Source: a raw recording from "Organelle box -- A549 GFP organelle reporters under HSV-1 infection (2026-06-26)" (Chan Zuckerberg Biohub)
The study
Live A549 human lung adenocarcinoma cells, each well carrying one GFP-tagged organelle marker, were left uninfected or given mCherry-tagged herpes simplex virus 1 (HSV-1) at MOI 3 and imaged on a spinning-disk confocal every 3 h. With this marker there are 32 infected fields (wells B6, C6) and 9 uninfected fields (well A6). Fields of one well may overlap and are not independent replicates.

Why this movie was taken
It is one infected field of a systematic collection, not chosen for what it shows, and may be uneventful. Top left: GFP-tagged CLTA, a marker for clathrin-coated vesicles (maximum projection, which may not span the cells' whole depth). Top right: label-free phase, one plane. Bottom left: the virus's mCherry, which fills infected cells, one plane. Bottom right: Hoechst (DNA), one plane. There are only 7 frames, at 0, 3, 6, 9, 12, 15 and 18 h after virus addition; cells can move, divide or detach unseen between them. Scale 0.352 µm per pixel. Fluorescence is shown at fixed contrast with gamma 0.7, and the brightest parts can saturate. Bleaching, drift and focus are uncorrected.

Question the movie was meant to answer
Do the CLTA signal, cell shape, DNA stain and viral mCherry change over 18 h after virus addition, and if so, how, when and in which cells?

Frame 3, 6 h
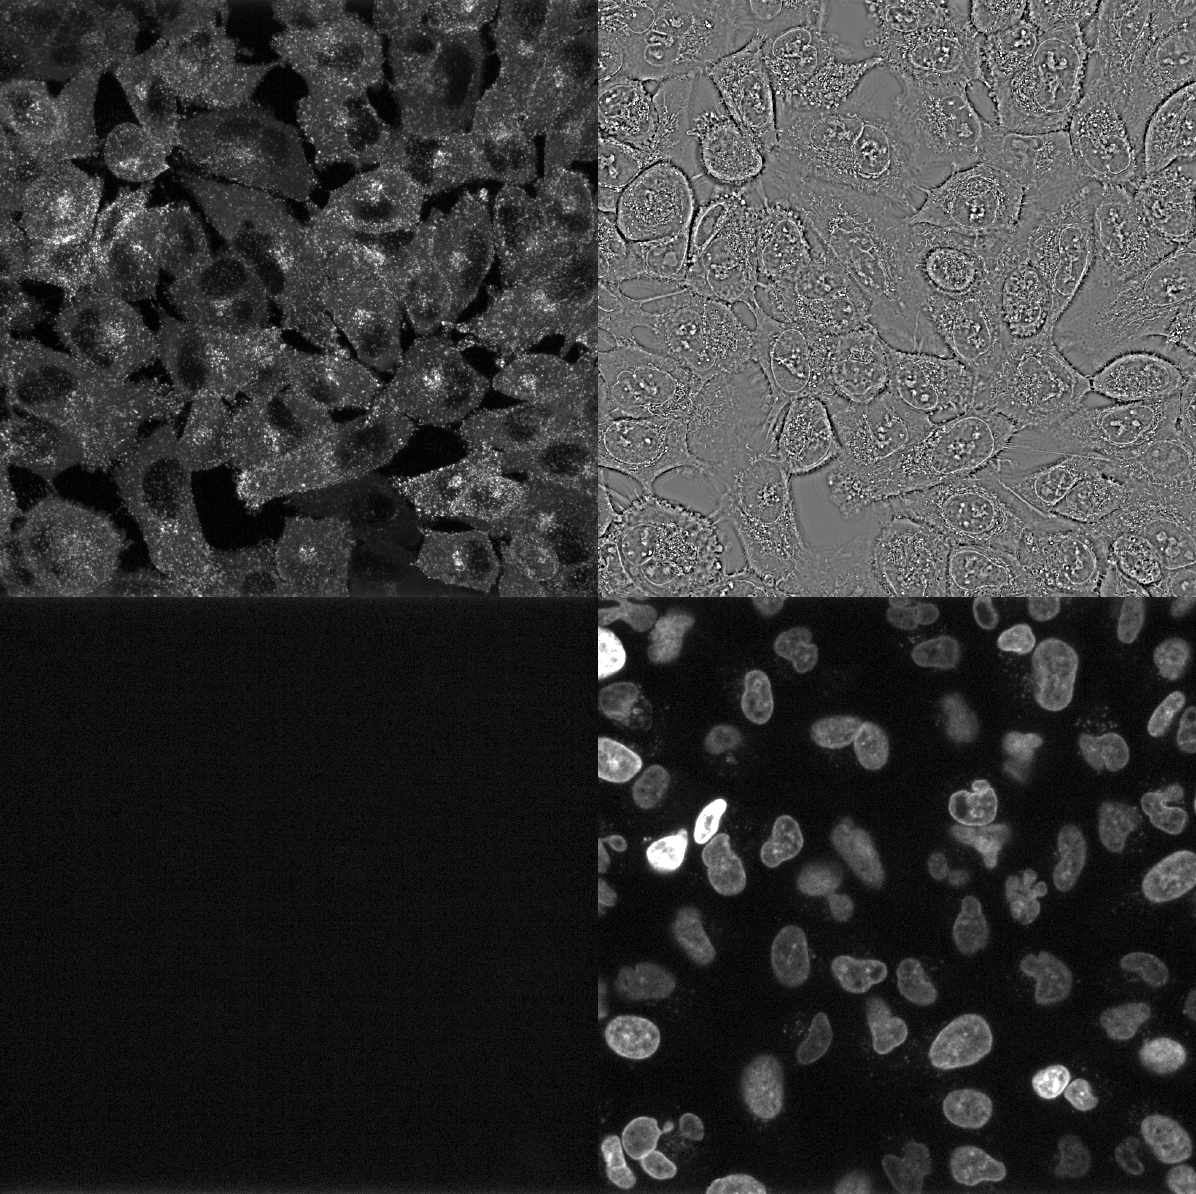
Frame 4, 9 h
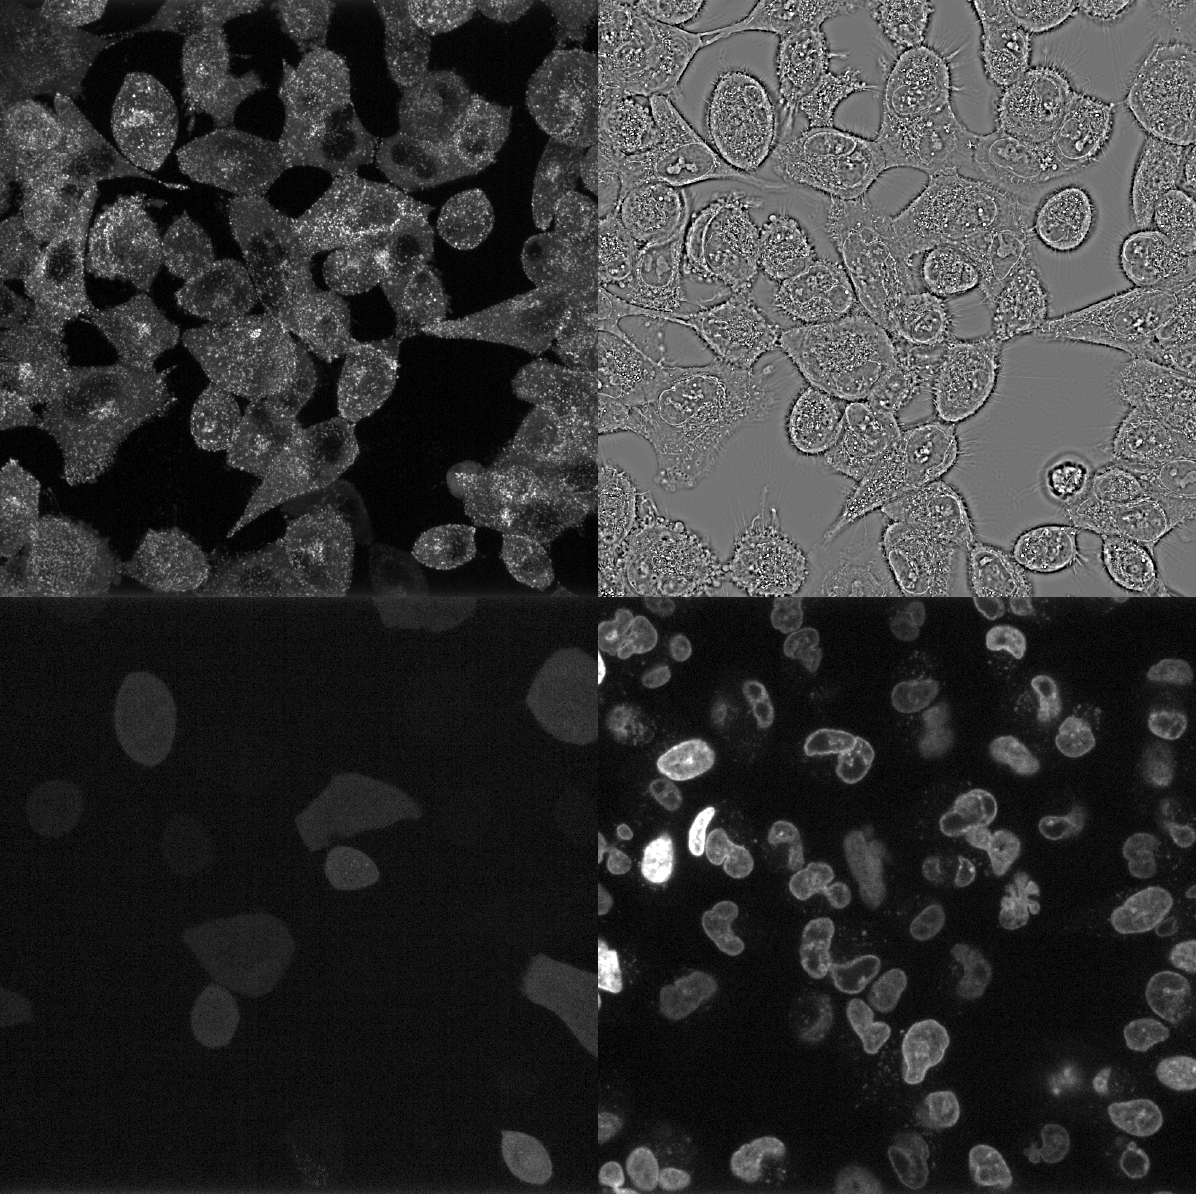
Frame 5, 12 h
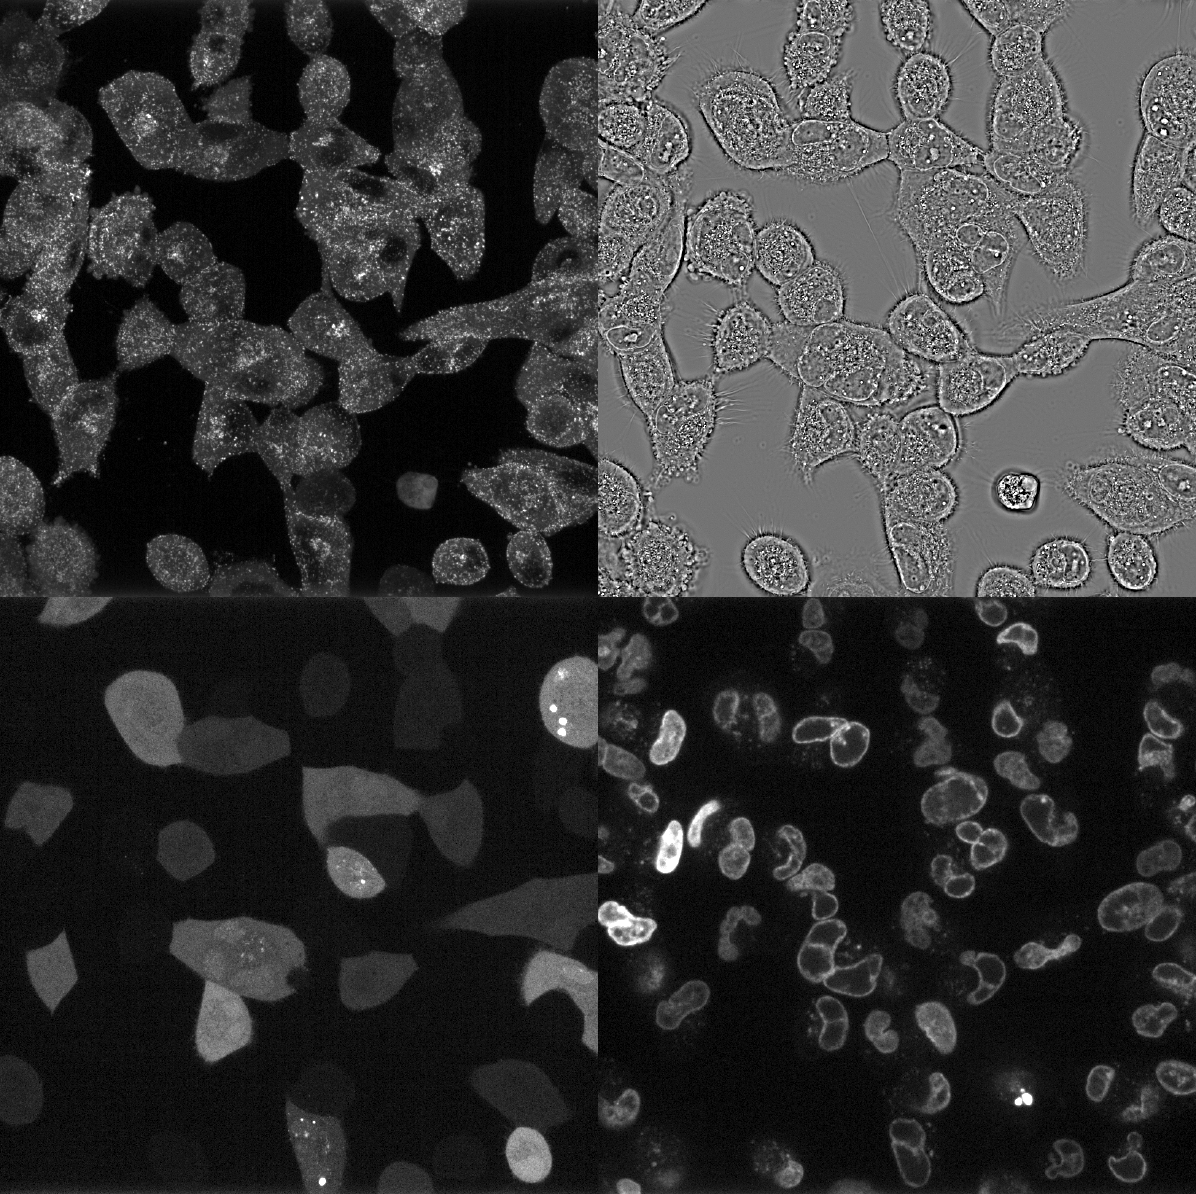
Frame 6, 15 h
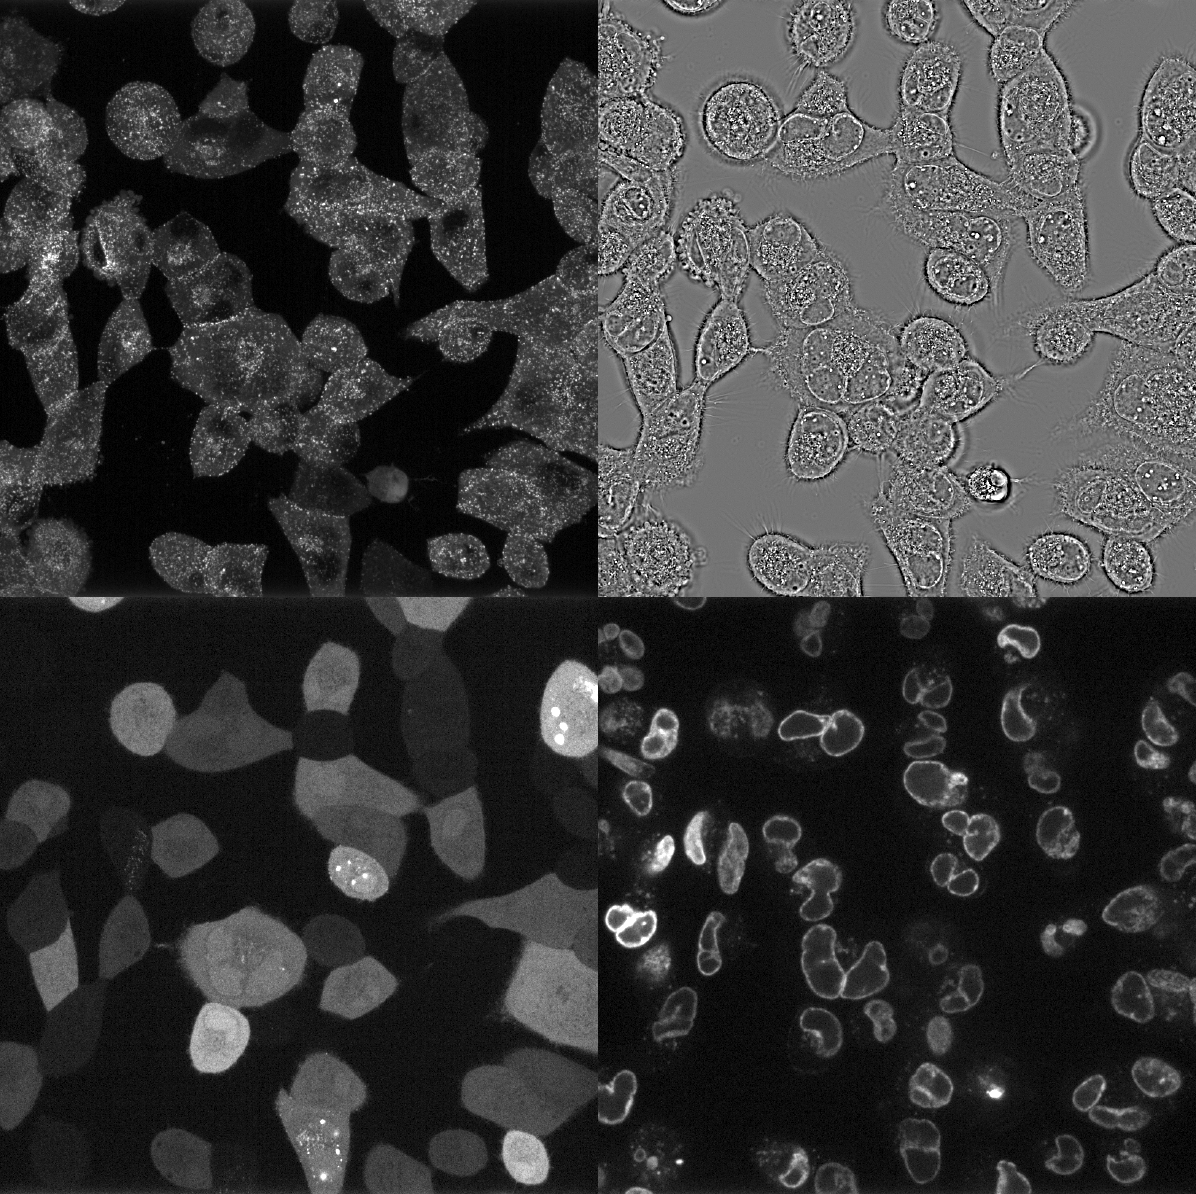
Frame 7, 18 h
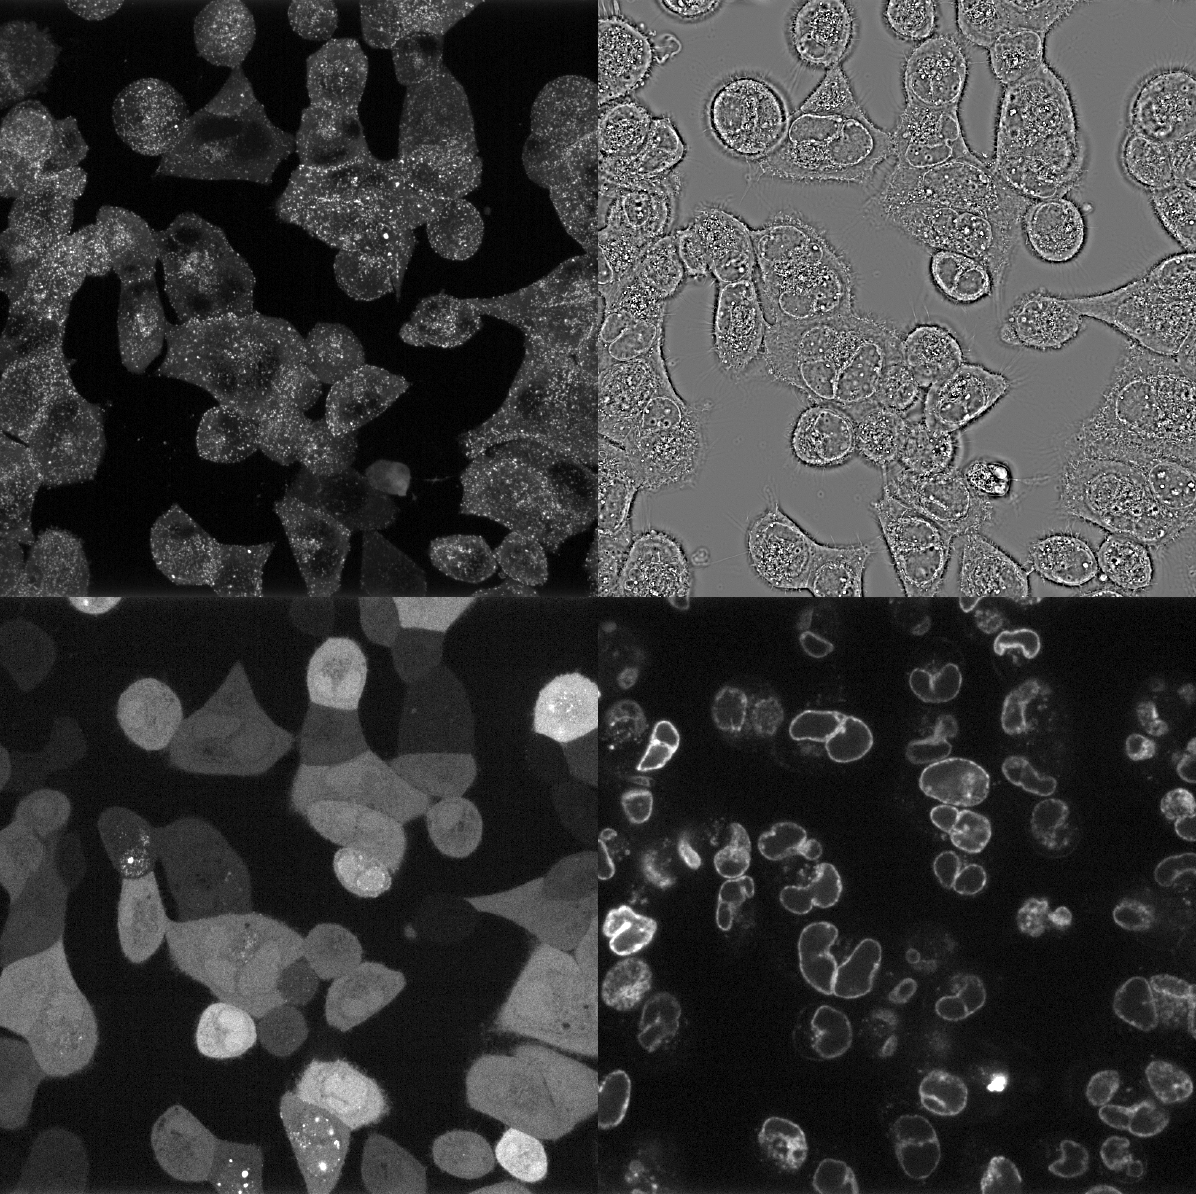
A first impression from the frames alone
A positive and a nearly dark cell probably fuse: the boundary is lost and mCherry is diluted with its total conserved. Seen: two cells at 15 h are replaced at 18 h by one outline holding both lobed nuclei. The clathrin-lined contact is gone, granules lie pooled between the nuclei, and mCherry is even, about half as bright, with a nearly unchanged total. Known: HSV-1 surface glycoproteins can drive cell-cell fusion. Inference: cytoplasmic mixing explains dilution with conservation better than new expression, which should raise the total. The 3 h gap leaves overlap or cell replacement open, and one reporter plane is only a proxy for total content.

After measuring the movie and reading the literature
Two herpes-infected cells merge and share viral mCherry
Between 15 and 18 hours after herpes virus was added, a red-glowing lung cancer cell and its dark neighbour were replaced by one outline holding both nuclei, with the red protein spread through it at about half its former brightness, most likely because the two cells fused.

The claim is about one pair of cells, with two similar pairs in one of three other infected movies. The tests that would settle it (z-stack, frames every few minutes, a fusion-blocked virus) do not exist in this record.

At 15 h two touching A549 cells sit just above the large binucleate cell. The upper is filled with viral mCherry. The lower is at background: 23.1 against a median of 23.2 in 21 empty tiles. A clathrin-rich line marks their contact. At 18 h there is one outline with both lobed nuclei, still separate, and the granular zone between them. The line and the mCherry step are gone.

The numbers behave as mixing predicts. The footprint is additive within 3%. mCherry concentration is 0.52 of the donor's, and its in-plane total rises 14%; this holds at +14 to +16% when the outlines are shrunk or grown. Nine hand-chosen positive cells changed 0.82-1.47-fold. Some measurements are less clean: GFP fell 8%, and 20% unevenness remains at 18 h, against 214% at 15 h. "Total conserved" is thus approximate and, from one plane, only a proxy.

In field_C_6_5 two further pairs merge between 15 and 18 h. A third pair there grew similar in mCherry while its clathrin-rich contact persisted, so similar brightness is not sufficient; loss of contact and donor dilution are both needed. Field_B_6_1 has one unproven candidate and field_C_6_1 none that is clear. At least seven hand-listed touching pairs in the main movie stayed separate. Two uninfected movies showed no obvious merger, a weak negative without mCherry.

Fusion is the best explanation, at about 90%. mCherry is a single plane, so projection cannot have made it uniform. That HSV-1 glycoproteins drove the fusion is inferred and untested, and the strain is not named. The partner's Hoechst rim/core ratio (2.29, against a 95th percentile near 1 in uninfected nuclei) suggests it was already infected, so I would not call it an uninfected partner.

The record has no paper. HSV-1 syncytium formation is established; the nearest paper opened scores it in fixed Vero cells (PMC10675736). What remains new is a live paired example with reporter dilution in A549, which I did not find in print after title-and-abstract searches. Its practical value is a caution: between 15 and 18 h, some changes in single-cell mCherry may reflect fusion rather than expression.

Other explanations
- Two cells still separated by an unseen membrane, equalised by chance, about 4%. Equalisation without fusion does occur, but there the dim cell rose and the contact stayed visible. Here the donor fell to 0.58, unlike all nine reference cells, and the contact vanished.
- Donor overlapping or sliding over the recipient, about 3%. It predicts a persistent edge, a brightness step or a reduced footprint; none is seen.
- Donor lost or replaced and the recipient starting its own expression, about 2%. Both characteristic nuclei remain, and footprint, GFP and Hoechst are those of two cells.
- Pre-existing bridge between sister cells, under 1%. mCherry stayed sharply separate at 12 and 15 h.
- Bleaching, focus or projection, under 1%. mCherry is a single plane, not a projection, and neighbours did not dim alike. The maximum projection could hide a sloping contact in GFP, but could not create uniform mCherry.

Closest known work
- PMC10675736 (opened, passages read): nearest. HSV-1 isolates HB94 and HN19 form syncytia to different degrees, scored in fixed Vero cells by ZO-1 and Hoechst. Same: HSV-1 fuses cells into multinucleate ones. Differs: fixed endpoint, no content mixing. What is left as new is only a live paired example in A549 cells with reporter dilution.
- PMC5962101 (opened, passages read). Mutations in four HSV-1 genes make neighbours fuse, and wild-type virus forms syncytia under salubrinal. I saw no single-pair live dilution in the passages read.
- PMC13556964 (opened, passages read). Review of syncytium-forming HSV-1 and its fusion machinery; gives mechanism, not this measurement.
- PMC4431828 (not opened; abstract). VZV transfers GFP and cellular proteins into human axons; different virus and cells.
- PMC3177890 and PMC10892784 (not opened; abstracts). HSV-1 cell-cell fusion involving syndecan-1 and a hyperfusogenic gB.

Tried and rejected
- Region growing for reference cells leaked into neighbours at 18 h; those totals were discarded and disc medians used.
- field_C_6_5 (485,405)/(510,450): closer mCherry but a persistent clathrin-rich contact, not counted.
- field_B_6_1 (420,85)/(435,150): 73.8 and 139.7 become about 130-137 and the step is lost, but the cells rearranged and donor dilution is not shown; candidate only.
- field_C_6_1 (310,80)/(310,125): both sides brightened and a contact line may remain, not counted. The elongated cell at (100,300) and the main movie's lower-left cells had no clear pair of parents.
- Multinuclearity alone was not used: uninfected field_A_6_5 also has clustered nuclei.
- The seven persistent pairs were hand listed, so no fusion rate is claimed.

